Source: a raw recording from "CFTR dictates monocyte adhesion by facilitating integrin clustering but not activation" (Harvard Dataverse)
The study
The authors ask how CFTR, the protein mutated in cystic fibrosis, affects monocyte adhesion and the integrins involved. Flow-chamber recordings were made on three days, with or without the chemokine CCL2 and with 0, 10 or 50 µM CFTR inhibitor.

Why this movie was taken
It is one of many fields collected to compare monocyte behaviour under flow between these conditions. This field has CCL2 and no inhibitor; no addition during the movie is recorded. The sheets label the run '5P10I10CCL2'; the paper describes a chamber coated with P-selectin and ICAM-1. Monocyte source (possibly human blood), shear stress and time since flow began are not recorded. 'Adherence' names the assay, not each cell's behaviour. The image is transmitted light with DIC-like relief, not fluorescence; no marker is present, so integrins cannot be seen. Dark bands at top and bottom appear to be the channel walls. There is one panel, 512 x 512 px, about 0.97 µm per pixel (inferred). All 30 raw frames are shown, 0.1 s apart (rate inferred), 0 to 2.9 s, with fixed contrast and no registration. Cell density differs between fields, and the short duration cannot show long-term adhesion.

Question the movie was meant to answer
With CCL2 and no CFTR inhibitor, how do monocytes in this field behave under flow over about 3 s, and which, if any, change position?

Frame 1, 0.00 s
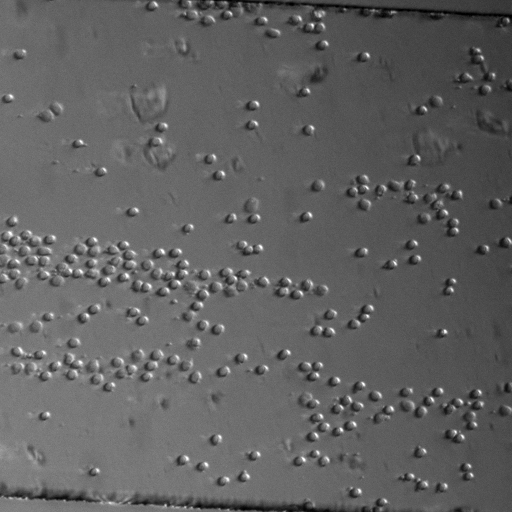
The monocytes here sit in a flow chamber that imitates an inflamed vessel wall, coated according to the paper with P-selectin and ICAM-1. In other work, P-selectin catches PSGL-1 on the monocyte through fast-forming, fast-breaking bonds, so the cell tethers and rolls. CCL2, acting through CCR2 and Gi signalling, then switches β2 integrins such as LFA-1 to a high-affinity state that grips ICAM-1 and arrests the cell. The study asks whether CFTR tunes this integrin step. With no inhibitor, this field is the CCL2 reference, and adhesion must be judged from whether cells hold position against drag.

Many monocytes, each roughly 10 µm across, already lie in focus at what is probably the coated surface. Most are round, with little sign of spreading, as expected of rolling or recently arrested cells; a few broader, fainter ones may be flattening or slightly out of focus. They gather in bands running along the channel, with open surface between. Bound cells may have captured others downstream, as leukocytes do through L-selectin and PSGL-1, but patchy coating or uneven delivery could produce the same pattern. One frame cannot separate arrested from rolling cells, or show that flow is acting.

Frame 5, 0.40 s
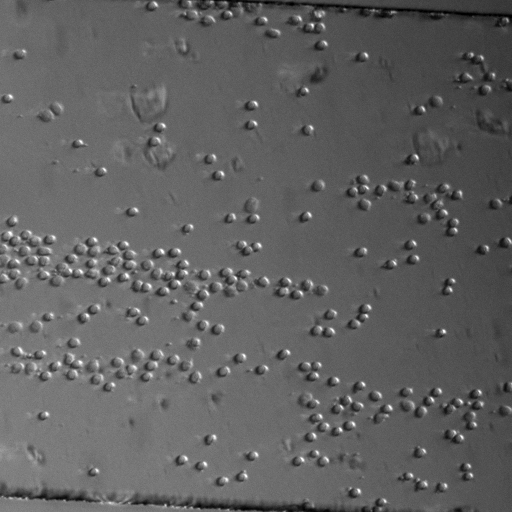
Flow is now evident, and the monocytes split into holding and rolling cells. Most cells in the dense bands keep their places within about a micrometre, while many isolated cells and small groups creep the same way along the channel, mostly 0.5 to 2 µm in 0.4 s. The surface marks and channel walls stay still, so this is not stage drift. A free cell crossing near one side wall between 0.1 and 0.3 s covers roughly 160 µm per frame, so a few µm/s is hundreds of times below free transport. It fits slow rolling, in which selectin bonds break at a cell's rear as new ones form in front, perhaps braked by partly activated LFA-1.

One isolated cell moves in a step: it holds until 0.1 s, slips about 4 µm by 0.3 s, then drops back to a slow creep, probably as a cluster of bonds fails and fresh ones catch it. Neutrophils on P-selectin make similar forward jumps when a membrane tether breaks (PMC4928115). Near the opposite side wall, a monocyte swings about 7 µm around a neighbour that stays put, toward its downstream side, as if partly held by it. The banded cells are the likeliest to be integrin-arrested, though 0.4 s cannot prove it.

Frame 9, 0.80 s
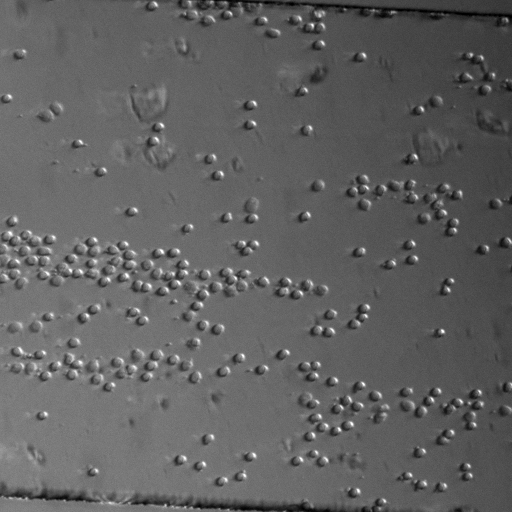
The same division persists: the dense bands stay anchored while isolated monocytes and small groups creep on downstream, again mostly 0.5 to 2 µm in 0.4 s. Continued slow movement suggests these cells are still replacing broken bonds rather than locking down, although integrins may already be braking them. The flow pulling at them is strong: at 0.8 s an unbound cell is only a faint streak, moving at 3 mm/s or more.

Near the mixed cluster, one monocyte goes much faster than the creepers. It sits on the upstream side of a partner until 0.6 s, blurs at 0.7 s, and by 0.8 s lies on the partner's downstream side, about 15 µm away, while the partner moves only about 2 µm. Its surface bonds probably failed, and contact with the partner may have held it as drag carried it around, as in the swing seen earlier; passive deflection followed by recapture is also possible.

Within the cluster, another monocyte, which had been creeping about 1 µm per frame, suddenly loses contrast at 0.8 s. It may be starting to move during the exposure or lifting out of focus, so its detachment is not yet established.

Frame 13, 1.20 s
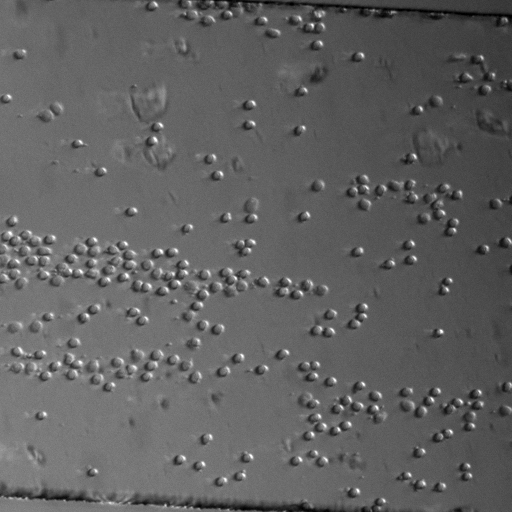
The monocyte that lost contrast inside the mixed cluster was slipping, not leaving. By 0.9 s it is sharp again about 8 µm downstream of where it sat at 0.7 s, and it then slows to about a micrometre per frame beside a broader cell through 1.2 s. Its bonds probably failed together and new contacts, to the surface or that neighbour, caught it within about 0.1 s.

An isolated monocyte slips more gradually: it starts to go by 0.9 s, has moved about 5 µm by 1.0 s, then slows to under a micrometre per frame. Such stop-and-go motion fits selectin-bond turnover, perhaps with integrins helping to end each slip. The free cell seen at 0.8 s had just passed along the same line, so a jostle could have started this slip, though that is a guess. In one pair, the downstream cell instead creeps about 4 µm, drawing ahead of its slower partner.

Near a side wall, the monocyte that swung around its neighbour in the first 0.2 s now leaves that neighbour: it stretches at 1.1 s and is a streak downstream by 1.2 s, moving fast during the exposure, while the neighbour stays. Whether it will be recaptured is not yet clear. The dense bands still hold, consistent with firm adhesion under CCL2, though integrin state remains unseen.

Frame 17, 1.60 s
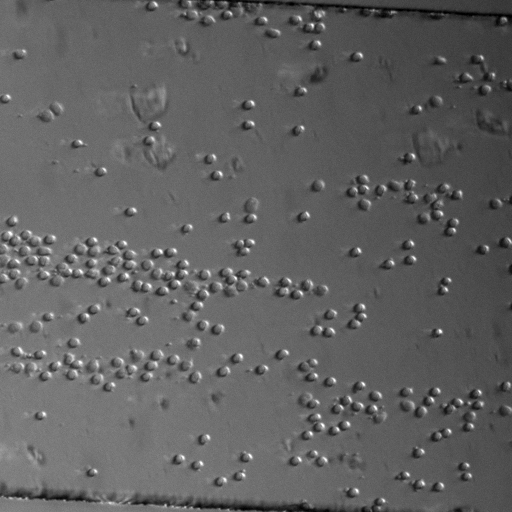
The fast monocyte near the side wall is recaptured, but only loosely. It covers about 13 µm in the first 0.1 s, comes back into sharp view and slows to a micrometre or two per frame. At 1.6 s it blurs again, so it is probably slipping anew. Its few selectin bonds seem able to brake it but not to stop it.

Round monocytes elsewhere keep creeping downstream, mostly by 0.5 to 2 µm. One at the downstream edge of the mixed cluster, part of a tight trio, shifts about 3 µm sideways as well as 3 µm downstream, riding up against the neighbour that blocks its way; cell contact can evidently deflect a moving cell.

The broader, fainter monocytes, by contrast, hardly move, even where they lie alone or beside a creeping cell. This favours flattening over defocus: a wider contact allows more integrin–ICAM-1 bonds and a lower profile meets less drag. Some round, isolated cells also hold still, so spreading is not required for arrest over this time. The dense bands stay anchored, apart from slight creep at their edges.

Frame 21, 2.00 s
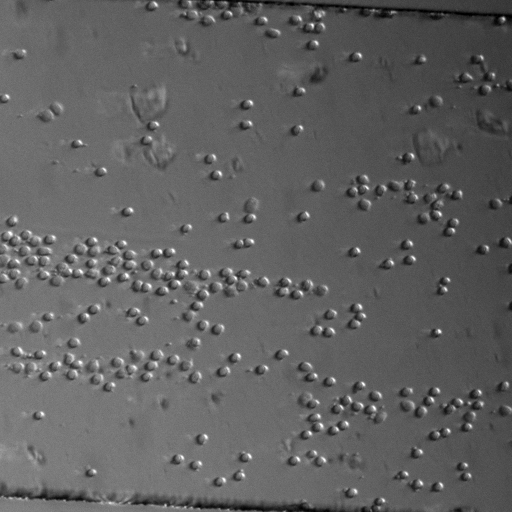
Two monocytes now lose their hold altogether: adhesion under CCL2 is not permanent for every cell. The first is the trio member that had been edging sideways past its neighbour at the edge of the mixed cluster. It sits apart from that neighbour at 1.6 s and is gone at 1.7 s, when a faint streak runs downstream from the trio for about 200 µm. Its way round the blocking cell probably opened just as its last bonds failed.

The second sits in an isolated trio. It starts to slide by 1.7 s, is distorted and blurred by 1.8 s, has slid about 5 µm along its downstream neighbour by 1.9 s, and is gone at 2.0 s, again leaving a streak downstream. Freed, these cells travel at roughly 1.6 to 2 mm/s, the speed of the flow near the surface. In both trios the partners stay, so these are single-cell bond failures rather than a surge in flow. The slow slide before release suggests a few last bonds, to the surface or the neighbour, briefly restrained the second cell.

The fast monocyte near the side wall travels another 18 µm or so, mostly by 1.7 s, then slows again to 1 to 2 µm per frame. This second braking supports repeated, weak recapture. Scattered cells keep creeping, while the dense bands hold.

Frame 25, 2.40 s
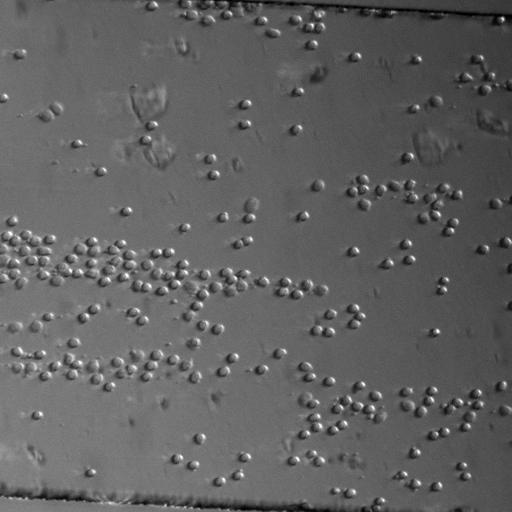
A passing cell is now caught from the flow, the one arrival of this kind so far. A small body comes in along a side wall as a streak at 2.2 s, at about 1 mm/s, and is stopped by 2.3 s just past a creeping monocyte; at 2.4 s it is sharp, about 15 µm downstream of that cell. It looks like a small cell, though a fragment is possible. Brushing the bound monocyte may have slowed it enough for surface selectin bonds to form, as in secondary capture, but only the place and timing point to this.

The bound monocytes meanwhile creep or hold, with no further clear loss. Many scattered cells move another 0.5 to 2.5 µm downstream in small increments rather than jumps, suggesting bonds are lost and replaced one or a few at a time. Some lone monocytes and nearly all of the dense-band cells stay put, so neighbours are not needed for arrest.

Contact still matters locally. In a compact trio, one monocyte creeps about 3 µm while its two partners barely move. In the pair left behind by the monocyte released at 1.9 to 2.0 s, the upstream cell shifts about 2 µm sideways, probably as the remaining contacts readjust.

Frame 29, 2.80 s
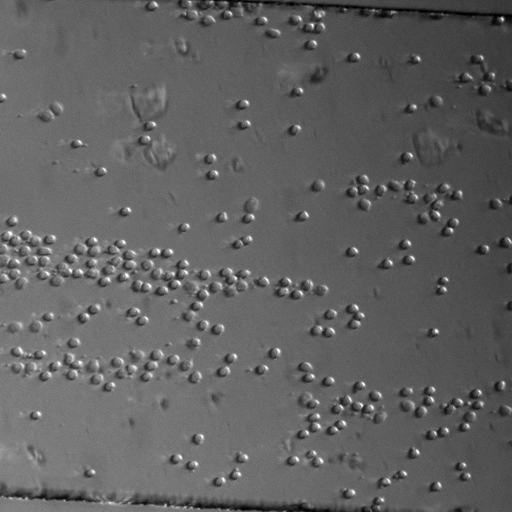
Monocytes that lose their grip here can regain it within a tenth of a second. In an isolated loose trio near one side wall, the middle cell creeps slowly and blurs at 2.6 s. By 2.7 s a cell lies about 28 µm downstream, beyond the partner, and it barely moves through 2.8 s. This is almost certainly the same monocyte, because no passing cell is seen arriving or leaving there at that moment. It rests too far from the partner to be held by direct body contact, so new surface bonds probably caught it.

The small body captured at 2.3 s fares worse. It is still held at 2.5 s, now blurred, and at 2.6 s it is gone, leaving a streak that moves away downstream at about 1 mm/s. Its tether lasted only about 0.2 s, as expected of one or a few selectin bonds with no integrin arrest.

A lone monocyte between the lower band and the mixed cluster makes a smaller step, about 3.5 µm between 2.6 and 2.7 s. Many scattered cells still creep, mostly 0.5 to 2.5 µm, whereas the dense bands and broader cells hold, apart from slight creep at band edges. CCL2 thus coexists with both firm holding and reversible adhesion in this field.

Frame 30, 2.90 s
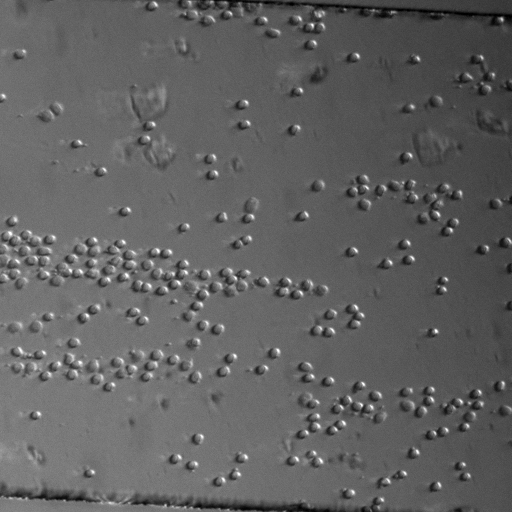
Adhesion here ends the recording as it began, with most monocytes anchored and a minority shuffling downstream. The clearest move is a round monocyte lying just downstream of a broader, fainter one: it slips about 2 µm in 0.1 s while the broader cell stays put. That is too small a step for complete release, and probably reflects a few bonds giving way while others hold. Two neighbours at the edge of the upper dense band also creep by less than a micrometre, but the band's interior holds. The monocyte that was probably recaptured near the side wall stays within about a micrometre, so its new hold has lasted at least 0.2 s.

Over 2.9 s, then, monocytes with CCL2 and no CFTR inhibitor mostly hold against flow, while others creep, slip and are recaptured, and at least two are lost. This fits integrin arrest alongside selectin-supported rolling, but the movie shows neither molecule, and CFTR's role needs the inhibitor fields.

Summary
This chamber imitates an inflamed vessel wall. In other work, short-lived P-selectin bonds let monocytes tether and roll, and CCL2 signalling activates β2 integrins that grip ICAM-1 and stop them. Each cell's motion reflects drag against its bonds.

At 0 s most monocytes already lay on the surface, many in dense bands. By 0.4 s they had divided into two groups: band cells and some lone cells held, while scattered cells crept downstream. Of about 215 monocytes followed throughout, roughly 70% moved less than 2 µm and 30% more than 3 µm. Most of these movers went 4–12 µm by 2.9 s (a few up to 19 µm), probably by exchanging a few bonds at a time. Unbound cells cross as faint streaks at 1–3 mm/s, hundreds of times faster. Rotation is not resolved, so some creeping cells may slide rather than roll.

Others slipped abruptly and slowed again (by 0.3, 0.9, 1.0 and 2.7 s), as if bond clusters failed and new ones formed. One monocyte near a side wall swung round its neighbour, left it by 1.2 s and travelled about 59 µm overall, braking repeatedly and barely moving after 2.4 s. Two left their trios for the flow, at 1.7 and 2.0 s, while their partners stayed. One small body was caught from the flow at 2.3 s and lost again by 2.6 s.

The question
The movie answers this clearly for short-term movement, but only partly for adhesion. Most monocytes hold position from 0 to 2.9 s, especially inside the dense bands. Scattered cells, small groups and a few band-edge cells change position; comparing 0.00 with 2.90 s shows the slow creep. The frames at 0.7–0.9, 1.1–1.7 and 2.6–2.7 s show faster slips, those at 1.6–2.0 s two clear losses, and those at 2.2–2.6 s a brief capture. No cell clearly arrives from free flow and stays bound.

Two same-day fields without CCL2 support reading the holding as chemokine-driven: nearly all their monocytes crept, crowded or not, and only about 15 of 400 moved less than 2 µm, whereas about 85% did so in a second CCL2 field. Holding for 3 s still does not prove integrin arrest, because neither integrins nor selectin bonds are visible, and no field without inhibitor can show what CFTR does. In other work, monocytes lacking CFTR activate integrins normally but cluster them poorly (PMC13685610).

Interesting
1. Lone monocytes less than 20 µm apart can behave oppositely: one holds for the whole movie while its neighbour creeps about 6 µm. The difference is clear. It could reflect CCR2 or integrin activity, monocyte subset, time since capture, or patchy coating. Label CCR2, CD14/CD16 and active β2 integrin, and image the coating.

2. Neighbours redirect and may restrain moving monocytes. One passes around a partner between 0.6 and 0.8 s and ends on its downstream side; another edges sideways past its neighbour by 1.6 s and is lost by 1.7 s; the passing body stopped just beyond a bound monocyte. The movement is clear, but adhesion between the cells is only moderately likely, since deflection and surface recapture could look alike. Block L-selectin or PSGL-1 on the cells, keeping P-selectin capture in mind, or mix in inert beads.

3. Broad, faint monocytes hardly move, even beside creeping round cells. They may have flattened, gaining contact area and reducing drag, though round cells also hold. Moderately sure, because defocus could mimic flattening. Measure footprint by interference reflection, then raise shear with and without β2 blockade.

